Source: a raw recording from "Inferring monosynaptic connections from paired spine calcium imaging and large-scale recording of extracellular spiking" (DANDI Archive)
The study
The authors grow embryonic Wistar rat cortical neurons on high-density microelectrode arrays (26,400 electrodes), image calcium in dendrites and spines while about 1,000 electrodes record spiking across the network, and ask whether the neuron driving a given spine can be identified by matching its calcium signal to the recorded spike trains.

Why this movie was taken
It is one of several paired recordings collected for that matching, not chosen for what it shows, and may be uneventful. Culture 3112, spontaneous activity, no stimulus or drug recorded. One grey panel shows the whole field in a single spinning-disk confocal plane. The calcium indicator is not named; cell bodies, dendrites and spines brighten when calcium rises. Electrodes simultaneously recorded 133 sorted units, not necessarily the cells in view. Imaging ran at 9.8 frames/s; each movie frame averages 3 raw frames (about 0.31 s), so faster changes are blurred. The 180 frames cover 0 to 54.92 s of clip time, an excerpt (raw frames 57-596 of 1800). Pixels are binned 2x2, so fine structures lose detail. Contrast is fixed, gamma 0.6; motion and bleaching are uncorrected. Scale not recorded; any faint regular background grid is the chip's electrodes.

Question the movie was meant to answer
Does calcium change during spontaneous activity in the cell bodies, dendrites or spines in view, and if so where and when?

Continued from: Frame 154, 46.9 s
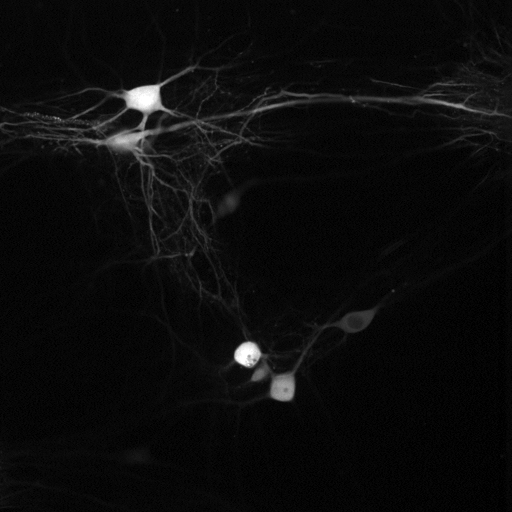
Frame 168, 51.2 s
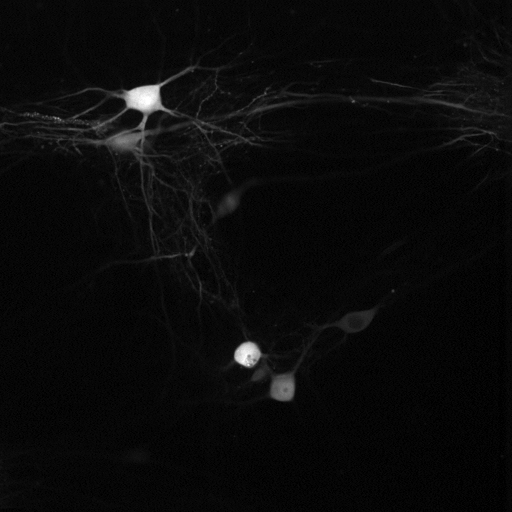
The network stays silent after its tenth burst, and the neurons that fired clear their calcium, with no eleventh burst by 51.2 s. The descending branches lose most of their signal by about 48.5 s. The second soma, its long process, the squarish soma, the round cell and its small neighbour dim more gradually, as pumps and exchangers probably outpace calcium entry. The multipolar neuron's dendrites also fall back to rest by about 49 s, and its soma keeps declining to its lowest level of the pause. More than five seconds have passed since the burst, longer than the shortest intervals, so readiness alone does not appear to trigger firing.

A single fibre at the field's edge brightens by itself at 48.5 to 48.8 s while all somata in view keep falling. Its parent cell probably fired a few spikes that failed to recruit the rest.

The short side process recovers mainly by about 48.5 s and then fades slightly. The blurred soma becomes clearer, regaining about a tenth by 51 s. A rise shared by soma and process fits cell-wide recovery of tonic calcium entry, though relief from acidification would look similar. No spine signals independently.

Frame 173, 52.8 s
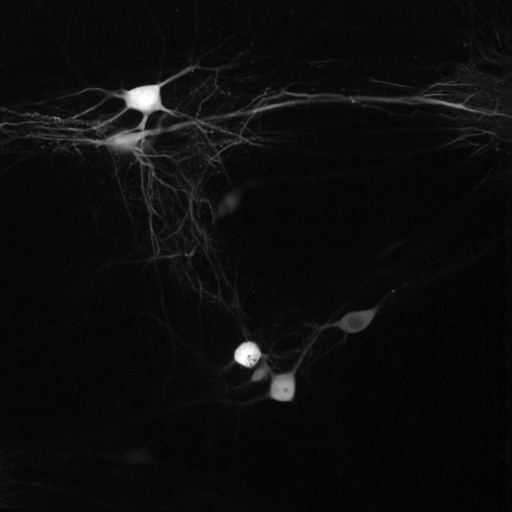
The network fires an eleventh clear burst about 5.5 s after the tenth. Calcium builds over two averaged frames, partial at 51.5 s and peaking at 51.9 s, so the burst probably began within the first or kept recruiting spikes into the second. The descending branches, long process, neurite bundle, dendrites radiating from the squarish soma and distant fibres all peak together, then the fine branches fade from 52.2 s.

The second, squarish and spindle-shaped somata, the round cell and the small neighbour brighten strongly by 51.9 s and remain raised at 52.8 s. The multipolar neuron is fully recruited, its thick dendrite doubling and its soma gaining 12%. The spindle neuron's fivefold rise matches the second, fifth and seventh bursts, all of which followed rests of more than five seconds; after rests of four to five seconds it rose about 1.6- to 3-fold. Such dependence on rest fits recovery of vesicle pools or of excitability, though neither is measured here.

The short side process hardly changes at 51.5 s, dims at 51.9 s, is faintest at 52.2 s, almost a third below rest, and recovers only partly; the blurred soma dims more weakly. The fall trails network drive by about one averaged frame but still cannot separate inhibition from acidification. No spine signals independently.

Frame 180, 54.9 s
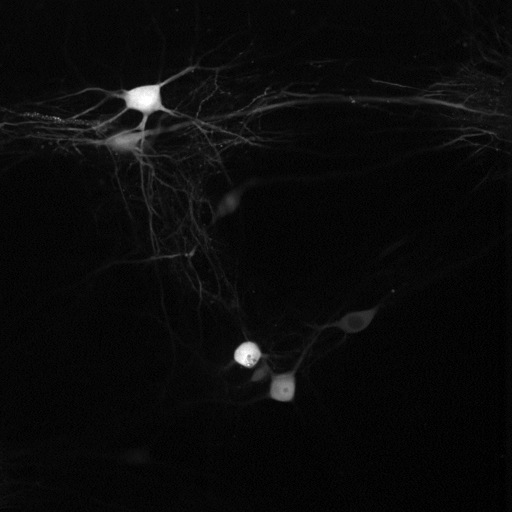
The network stays quiet after its eleventh burst, and the neurons that fired clear their calcium, with no further burst before the clip ends at 54.9 s. The descending branches and distant fibres fade first, mostly by about 54 s, while the second soma, its long process, the spindle-shaped neuron, the squarish soma and its small neighbour dim steadily, and the multipolar neuron's dendrites return nearly to rest. The round cell falls least, by about a tenth, which fits its bright, probably nearly filled indicator.

A spine-sized spot among the descending branches brightens on its own. It rises over 53.4 to 54.0 s, by about half, then fades, while the dendrites beside it keep dimming. It could be a spine receiving glutamate, or a swelling on a thin axon; its slow rise is unusual for one spike, and a single event cannot decide.

The short side process recovers much of its signal by 54.9 s, and the blurred soma and its process become clearer, with inhibition and acidification still unresolved.

Across the clip, calcium changes in whole arbors during eleven clear bursts, at least one partial, and a weaker event near 26.7 s; the round cell and thin neurites sometimes fire alone. Such synchrony would make matching one spine to one unit difficult, so the sparse events between bursts are probably the most informative.

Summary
These cultured cortical neurons behave as one recurrent network: mutual excitation recruits many cells into brief synchronized bursts, separated by quieter periods in which they clear calcium. Twelve network events appear, near 0.3, 5.8, 10.1, 14.4, 19.9, 23.6, 26.7, 33.4, 38.0, 41.7, 46.0 and 51.9 s, each matched by a peak of firing on the electrodes. Nine are full bursts; those at 23.6, 26.7 and 41.7 s, which follow the shortest rests (about 3 to 3.7 s), leave out part of the population. Rests before full bursts last about 4 to 7 s. In other cortical cultures, burst timing is well described by chance ignition after a refractory period set by cellular adaptation and synaptic depression [PMC3795681], which fits what is seen here.

In each full burst, calcium rises along whole dendritic arbors, usually within one averaged frame, and in every sharply focused soma in view, including the multipolar neuron and the round cell. This fits spike-driven entry through voltage-gated channels, with a possible synaptic contribution. Compartments mostly fill together and differ in emptying: fine branches take about one to two seconds, the second, squarish and round somata several. A short side process and the blurred soma dim after full bursts and recover over about three seconds.

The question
The movie answers mostly. Calcium clearly changes in cell bodies and dendrites: the descending branches, long process and neurite bundle are bright at 33.4 and 46.0 s and dim at 32.8 and 45.7 s. The second, squarish, small, spindle-shaped and round somata respond too, and the multipolar neuron's thick dendrites nearly double in full bursts although its bright, partly clipped soma gains only 5 to 12%. Smaller groups also fire alone: the round cell with its fine arbor at 17.2 s, a beaded axon-like neurite at 35.9 s, and a fibre at the field's edge at 48.8 s. Spines remain mostly unanswered: one spine-sized spot brightens alone near 54 s, but binning, frame averaging and whole-branch brightening could hide others. The firing order is also unresolved.

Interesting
Recruitment depends on rest. The spindle-shaped neuron brightens about fivefold in the four bursts that follow 5.5 to 6.7 s of rest, 1.6- to 3-fold after 4 to 5 s, and not at all in the three events after 3 to 3.7 s; the multipolar neuron, the small cell and a faint distant cell follow the same trend. I am confident of the pattern, unsure whether synaptic depression or adaptation causes it. Stimulating at set delays after a burst, with patch recording of synaptic currents, would separate them.

The short side process loses about a quarter of its signal after each full burst (lowest at 46.3 and 52.2 s, clear at 32.8 s), and the blurred soma about a tenth. They fall only slightly at 41.7 s and not at 26.7 s, so the fall needs the cells missing from those events. Inhibition that pauses tonic firing is plausible, as is acidification dimming the indicator. I am confident of the fall, not its cause. Patch recording, GABA-A block and a pH sensor would separate these.

In the squarish soma the nucleus fills about one to two frames after the cytoplasm and then empties in step with it, which suggests calcium diffusing in from the cytoplasm. In hippocampal neurons the nuclear envelope adds no measurable delay [PMC1950097], so distance and volume may explain the lag. Confidence is moderate; faster imaging with separate nuclear and cytoplasmic indicators would test it.

